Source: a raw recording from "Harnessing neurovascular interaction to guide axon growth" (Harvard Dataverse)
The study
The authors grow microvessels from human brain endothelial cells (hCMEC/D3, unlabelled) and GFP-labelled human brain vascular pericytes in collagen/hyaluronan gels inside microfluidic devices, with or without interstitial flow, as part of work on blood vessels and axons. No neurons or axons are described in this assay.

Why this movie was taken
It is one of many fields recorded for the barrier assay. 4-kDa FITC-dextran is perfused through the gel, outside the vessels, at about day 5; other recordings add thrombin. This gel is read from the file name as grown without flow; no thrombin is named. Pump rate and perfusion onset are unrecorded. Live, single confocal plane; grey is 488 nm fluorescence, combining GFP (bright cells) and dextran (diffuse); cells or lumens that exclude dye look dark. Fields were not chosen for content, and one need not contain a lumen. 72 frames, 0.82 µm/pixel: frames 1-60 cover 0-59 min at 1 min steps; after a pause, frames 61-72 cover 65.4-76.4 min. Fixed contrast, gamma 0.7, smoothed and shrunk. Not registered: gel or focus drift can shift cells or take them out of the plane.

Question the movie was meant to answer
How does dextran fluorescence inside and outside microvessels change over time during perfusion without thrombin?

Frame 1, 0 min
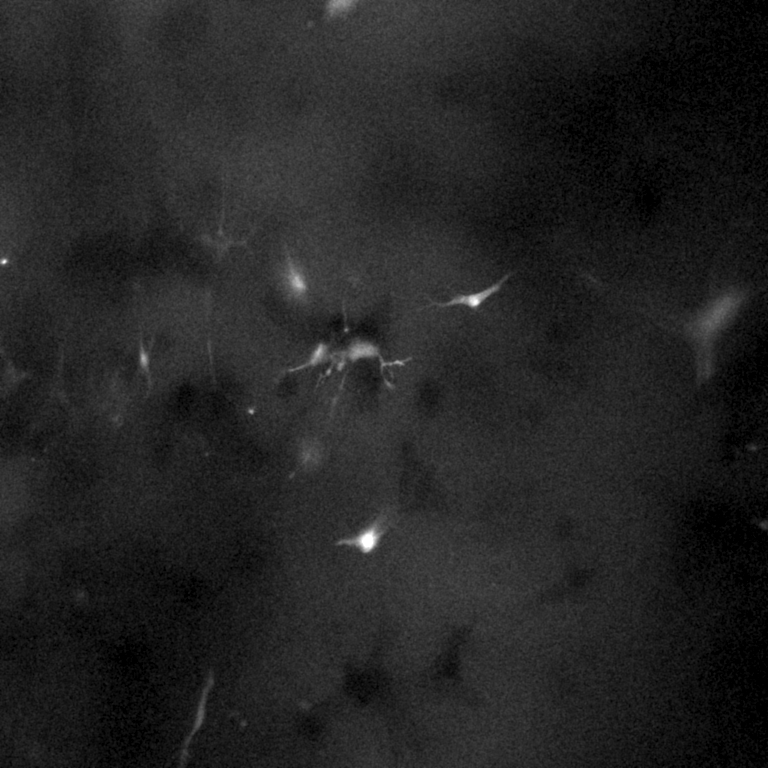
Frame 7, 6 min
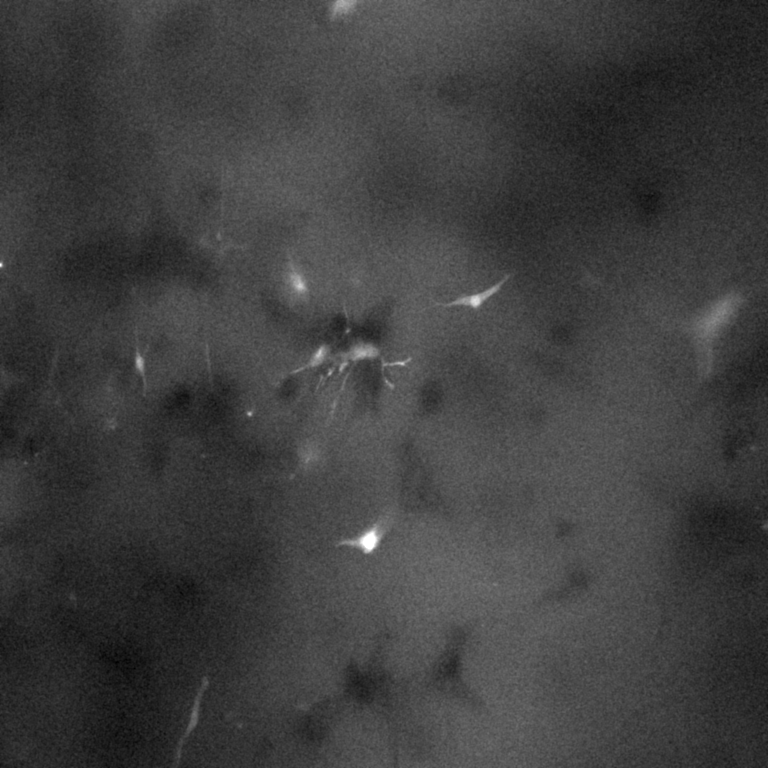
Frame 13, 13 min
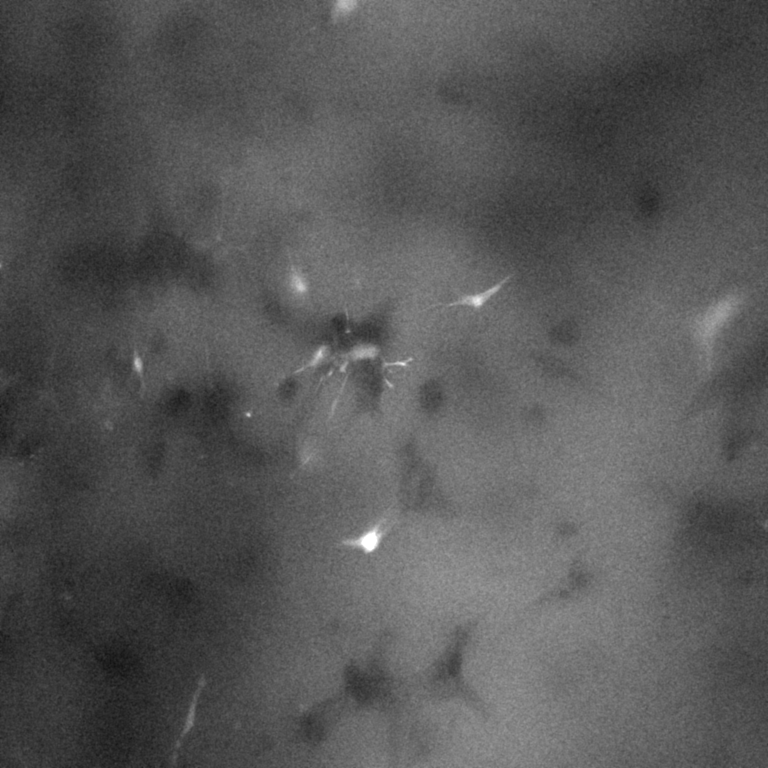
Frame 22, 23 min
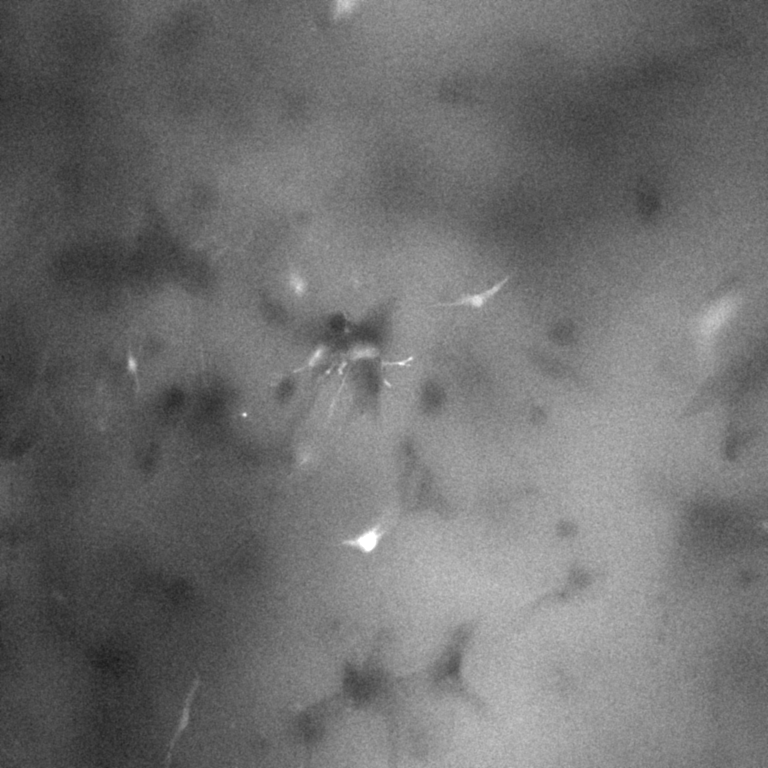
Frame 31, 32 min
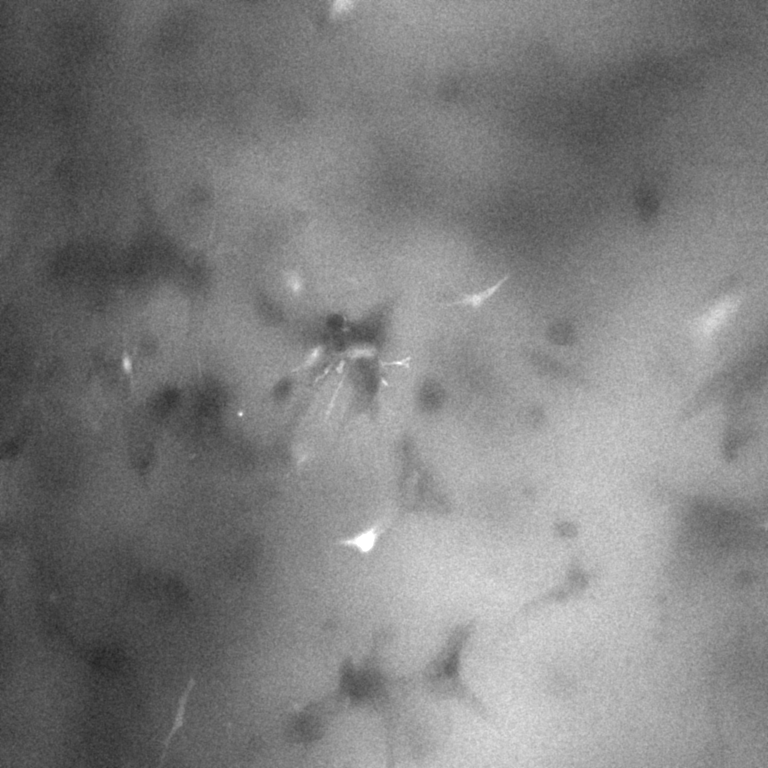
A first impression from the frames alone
The gel stretches one way, slows as dye loading slows, and restarts after the pause together with the dye step. Seen: bright pericytes, dark cells and a small bright speck on the left all drift outward. Central cells follow less and right-margin cells hardly move. The drift had nearly stopped by frame 60 and resumed after the pause, when dye also stepped up. Known: hydrated collagen/hyaluronan gels deform poroelastically under pressure or swelling, and embedded cells pull on them. Inference: dye entry and gel strain may share one driver, such as a change in perfusion pressure. If so, cells in a 'static' gel are mechanically loaded during the barrier test. Cell traction or slow gel detachment are alternatives. The common decay may also be coincidence.

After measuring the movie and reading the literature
Gel stretches in one field; dye link unsupported
In one field of a dye-leak test, the cell-filled gel stretched sideways by about 6 percent over 76 minutes, carrying cells up to about 25 micrometres, and sped up again after a recording pause, but the stretching did not follow dye entry and its cause was not recorded.

No test available here can show the cause: pressure, beads, dye-free perfusion and contractility inhibition were not recorded. What can be shown is movement of the matrix in one movie.

In that movie the gel stretches along x by about 6% in 76 min. Of 33 separate patches, 22 pass a forward-backward check and give 5.7% (3.9-8.2); all 3 far-left patches moved more than 15 px left, and all 4 right-hand patches less than 6 px. Pericytes, dark cells and a bright speck share the gradient. The same tracker reads 0.01% on a still texture under the real brightening background and recovers an added 5%. Single confocal planes are used, with no projection; smoothing and shrinking cannot create strain. Focus drift and joining files across the pause can alter individual tracks, but there is no jump at the join.

The reported time course is partly right. Motion is not strictly one-way, and the left side had not nearly stopped by frame 60. The restart is real for strain rate: 25 of 27 patches sped up leftward, and extension rose from 0.030 to 0.075% per min. Two results weaken this. In a measure built from few objects, the rise seems to begin before the pause. In the sister field 32 of 40 patches also shifted leftward in speed, by a smaller amount, so part may be common drift.

The link to dye is not supported. After the pause dye was flat while the gel sped up. The sister field had the same dye step, one-fifth of the extension and no strain restart. In another device dye rose tenfold with almost no extension. The correlation before the pause is no better than with time or with the other field's dye, and first differences are uncorrelated, though with only 9 points. About half of the dye step is ordinary loading; laser power or a dye pulse may explain the rest.

Passive slip, creep or settling of weakly held gel is the most likely class, by elimination. Pressure loading remains possible; cell traction fits poorly because gel moves away from the visible cluster. The large stretch occurs in 0 of 5 other movies, though two 0725 movies show large reversing gel shifts.

The passages read in the source paper do not report this. Slow relaxation of strained collagen gels is known (PMC6205953). What is left as new is one measured case, with a modest lesson: regions should be tracked when dye is measured in such fields.

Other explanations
1. Perfusion-pressure (poroelastic) loading of weakly held gel, decoupled from dye (0.2). For: strain rate rises after a pause in which equipment may have been handled. Against: no restart of strain in field15; no extension in dev3. Not testable without a pressure log.
2. Cell traction (0.08). For: steep strain near the central cluster. Against: gel extends away from the cluster. A contracting structure outside the field is not excluded; no inhibitor data.
3. Stage, thermal or focus drift alone (0.05). For: leftward speed change of about 0.05 px/min in 32 of 40 field15 patches; focus changes (upper pericyte contrast 197 to 39, partly from rising background; left cell 13 to 28). Against: 5.7% strain with an in-focus speck.
4. Isotropic swelling (0.05). Against: eyy slightly negative; field15 is nearer isotropic.
Dye step: exponential fits predict 122.9-123.2 at 65.4 min, 126.1 observed, so ordinary loading explains about half. Detector gain is unlikely (noise variance/mean 0.304 to 0.307). Laser power or a dye pulse cannot be separated: GFP changes are mixed (right blob about +2-4%, speck slightly down).

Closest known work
PMC6205953 (opened by keywords), nearest: poroelastic models of hydrated collagen gels against 5-10% confined compression and hold, with relaxation over hundreds to 2,000 s. Same: soft collagen gel, several-percent strain, slow relaxation. Different: acellular, imposed compression, no perfusion or dye.
PMC10539030 (opened by keywords): controlled interstitial pressure and flow in microfluidic gels, forces on cells from flow through poroelastic hydrogels. Same: pressure-driven flow through cell-laden gel. Different: passages seen report no slow gel strain in a barrier assay.
PMC11069407 (abstract only): collagen contracts towards glioblastoma spheroids; here motion is away from the visible cluster.
PMC10721650 (abstract only): collagen-hyaluronic acid gels with tunable plasticity; related gel, different question.
Left as new: only a measured local 6% extension in one field of this assay. Search limited to open titles and abstracts.

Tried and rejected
Uniform stage drift (cannot give strain; field15 differs). Brightening background as a false stretch (null 0.01%). Detector gain step. Minute-scale strain-dye coupling. Position jump in the pause. 11 of 33 patches fail the forward-backward check and were dropped. The first tracker gave no complete tracks in the 0725 movies; a larger search and vertical blur gave 434 and 263 good tracks. Dye arrival as a flow direction: nearly uniform here (0.14 to 0.09 across columns), uninformative. Thrombin movies not opened (limit of 5).

